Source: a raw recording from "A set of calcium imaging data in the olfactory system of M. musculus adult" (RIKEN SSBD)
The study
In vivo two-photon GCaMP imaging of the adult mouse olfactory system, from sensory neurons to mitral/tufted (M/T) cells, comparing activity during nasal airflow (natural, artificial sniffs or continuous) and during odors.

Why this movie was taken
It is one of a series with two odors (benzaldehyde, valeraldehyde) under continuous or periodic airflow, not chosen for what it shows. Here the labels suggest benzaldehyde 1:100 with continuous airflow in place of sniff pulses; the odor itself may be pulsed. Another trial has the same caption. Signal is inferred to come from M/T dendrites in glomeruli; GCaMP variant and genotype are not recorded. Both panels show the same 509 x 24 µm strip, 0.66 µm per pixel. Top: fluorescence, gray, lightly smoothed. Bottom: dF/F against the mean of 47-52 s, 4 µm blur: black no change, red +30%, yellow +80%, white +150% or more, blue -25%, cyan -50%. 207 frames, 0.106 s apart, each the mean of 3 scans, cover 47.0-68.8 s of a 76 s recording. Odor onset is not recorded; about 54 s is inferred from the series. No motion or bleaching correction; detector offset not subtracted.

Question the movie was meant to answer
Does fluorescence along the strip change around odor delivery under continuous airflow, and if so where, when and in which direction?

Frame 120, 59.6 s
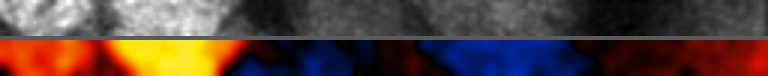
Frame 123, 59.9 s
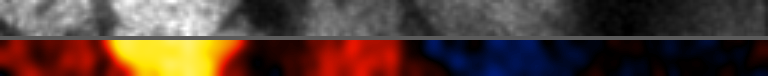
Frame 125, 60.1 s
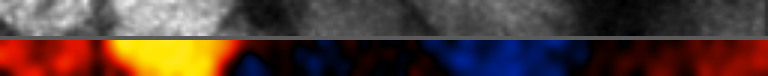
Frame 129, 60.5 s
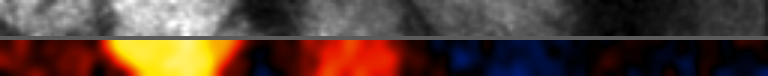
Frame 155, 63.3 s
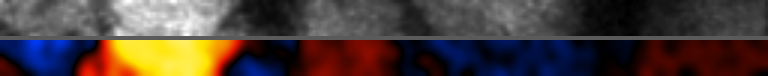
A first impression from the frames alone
The third glomerulus's last burst is not switched off, so each earlier burst was probably ended by an active stop signal. Seen: in each cycle the third tuft loses its calcium signal within about 0.2-0.3 s (for example +33% at 59.8 s, +8% at 60.0 s, baseline at 60.1 s). Its tenth burst peaks near +35% at 60.4 s, stays above +30% to 60.7 s, is still about +20% near 61.9 s and takes more than two further seconds to fade. The same indicator in the same neuropil therefore shows a fast and a slow fall, so GCaMP decay alone does not set the rate. Inference: during the train something truncates the excitation, and the missing next cycle unmasks a long intrinsic or synaptic tail. The normal cut-off falls at the far-left tuft's trough, before that tuft's next rise, so the far-left tuft is a poor candidate. An earlier-phase glomerulus outside the strip, local periglomerular feedback or the odor pulse's own falling edge fit better. An odor-off response or a longer last pulse could mimic this.

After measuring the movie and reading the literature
A glomerulus's last odor burst lingers, unlike earlier ones
In one spot of a mouse's smell-processing region, the first nine calcium bursts during a rhythmic odor each end within a third of a second, but in both recordings made this way the tenth runs on into a seconds-long glow as the odor response ends, and the movies cannot tell whether the earlier bursts were actively stopped.

The observation holds for one glomerulus in 2 of 2 trials; the stop signal is untested. During benzaldehyde under continuous flow the third glomerulus bursts ten times, every 0.6 s. In the main movie nine bursts fall to half within 0.09-0.17 s, while the tenth takes 0.72 s and stays raised for seconds. Three frames after the peak the first nine keep -0.07 of their height on average and the tenth 0.68, 9.8 standard deviations away; the repeat gives 0.03 against 0.37, 9.3 standard deviations. Half-fall in the repeat differs less, 0.10-0.19 s against 0.26 s. In both, the tenth burst follows its predecessors' average until frames 129-130, where the fall should come. Frame averaging or drift would not single out one burst in ten twice.

The other movies change what the tail is. In 2 of 2 continuous-flow valeraldehyde trials this glomerulus has no comparable burst train; it averages 13-15% below baseline, then 11-14% above it. In the one periodic benzaldehyde trial it is mildly depressed, then rebounds with sniff-locked peaks. The periodic valeraldehyde trial shows suppression without sustained rise. The afterglow is therefore best read as an odor-off rise, and need not be the tail of the preceding burst.

Were the earlier bursts cut off? The timing allows it: the missing fall comes within one or two frames of the moment the far-left and far-right glomeruli fail to begin an eleventh cycle, in 2 of 2 trials. Four results speak against it or weaken it. Troughs between bursts are not below baseline (0 of 9 and 1 of 9 unusually low). Sniff-locked bursts after odor in the periodic trial also fall quickly, to 0.01-0.42 of peak in three frames, without an odor-evoked cycle. The off step begins at frames 129-131 in all four continuous-flow trials, with or without bursts, and is of similar size, as if simply added. And this glomerulus departs about a frame before the left and right ones in 3 of 3 benzaldehyde trials, so these are poor sources of the stop. I give a separate off rise about 45%, one release process cut short each cycle about 35%. A fast fall shows that firing stops, not that inhibition stops it.

Off responses of mitral cells, slow glomerular tails and suppression linked to reduced glutamate are in print. What is left is the burst-by-burst comparison in one glomerulus. The source paper could not be opened and may plot these traces. Omitting one mid-train pulse, with a vapor trace, would decide.

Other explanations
1) Separate off rise on top of self-ending bursts, no stop signal: about 45%. For: the steps; the larger last peak in Bz_10; fast falls after odor in Bz_11. 2) One release process cut short by each next cycle: about 35%. For and against as above; the stop could be bulb inhibition or reduced sensory input, not separable here. 3) A long intrinsic or synaptic tail of each burst, unmasked (the first reader's version): about 8%. Against: off rises without a burst train (2 of 2 valeraldehyde continuous trials) and sniff-locked rebound in Bz_11. 4) Longer last pulse or residual odor: about 8%. Against: left and right tufts' last bursts end on time in 2 of 2; an off rise also follows valeraldehyde, which suppresses this tuft. Residual odor acting on this tuft alone is not excluded. 5) Artefact: under 4%. Averaging 3 scans into 0.106 s frames blurs timing by about a frame but cannot make one burst of ten slow in two trials; blur, fixed baseline window, slow drift and the 0.5 px shift would not switch on at f129; the excerpt ends at 68.8 s, so only the tail's very end is cut. Scattered light from a bright neighbor is possible at small scale (columns 85-100 rise 7-10%), but the gaps beside tuft 3 do not rise.

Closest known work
Nearest: PMC4219419 (passages opened): two-photon imaging in the mouse bulb; mitral cells occasionally show off-responses, none detected in almost 1000 tufted cell-odor pairs. Same: a rise after odor end. Differs: single cells, filtered over 1 s, no burst-by-burst comparison. What is left as new is only that comparison in one glomerulus. PMC8059884 (passages opened): glutamate and calcium in M/T dendrites; prolonged increases that return slowly after odor offset, and suppression that often accompanies reduced glutamate. Differs: the passages read do not describe a last-cycle contrast. PMC3578271 (passages opened): off and inhibited responses of juxtaglomerular neurons; a different cell class. PMC6397952 (passages opened): M/T cells that respond to concentration decrements, reminiscent of off selectivity; spikes per sniff. PMC9145232 (passages opened): M/T cells follow pulsed odor, and GABA-receptor clamping changes this; no last-pulse comparison in the passages read. PMC6597857 (passages opened): inhalation-linked suppression. PMC3610170 (passages opened): apparent offset responses can come from sniff bursts. PMC8578712 and PMC5179112: seen in search only, not opened.

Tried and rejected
Motion, uneven tuft regions and bleed-through into the gaps beside the tuft: not supported, though one other gap rises 7-10%. A longer last pulse seen by all glomeruli: against. Suppression below baseline between bursts in the benzaldehyde continuous trials: tested, not found, although my first version leaned on suppression seen only in other conditions. My first version also said the missing fall matches the first departure of 'the other tufts': true only of left and right in both trials; the fourth tuft does so in Bz_9 but not Bz_10, the second in neither. Deconvolution with an assumed 0.2 s decay: not used, indicator unknown. Sub-frame order: the fold suggests about 0.1 s lead, about one frame. Interpolated peak picking in a check duplicated some neighboring peaks; only the left tuft's and last-burst values are used. The 0.6 s rhythm under continuous flow cannot be assigned to odor pulses or to a bulb rhythm without a stimulus trace.

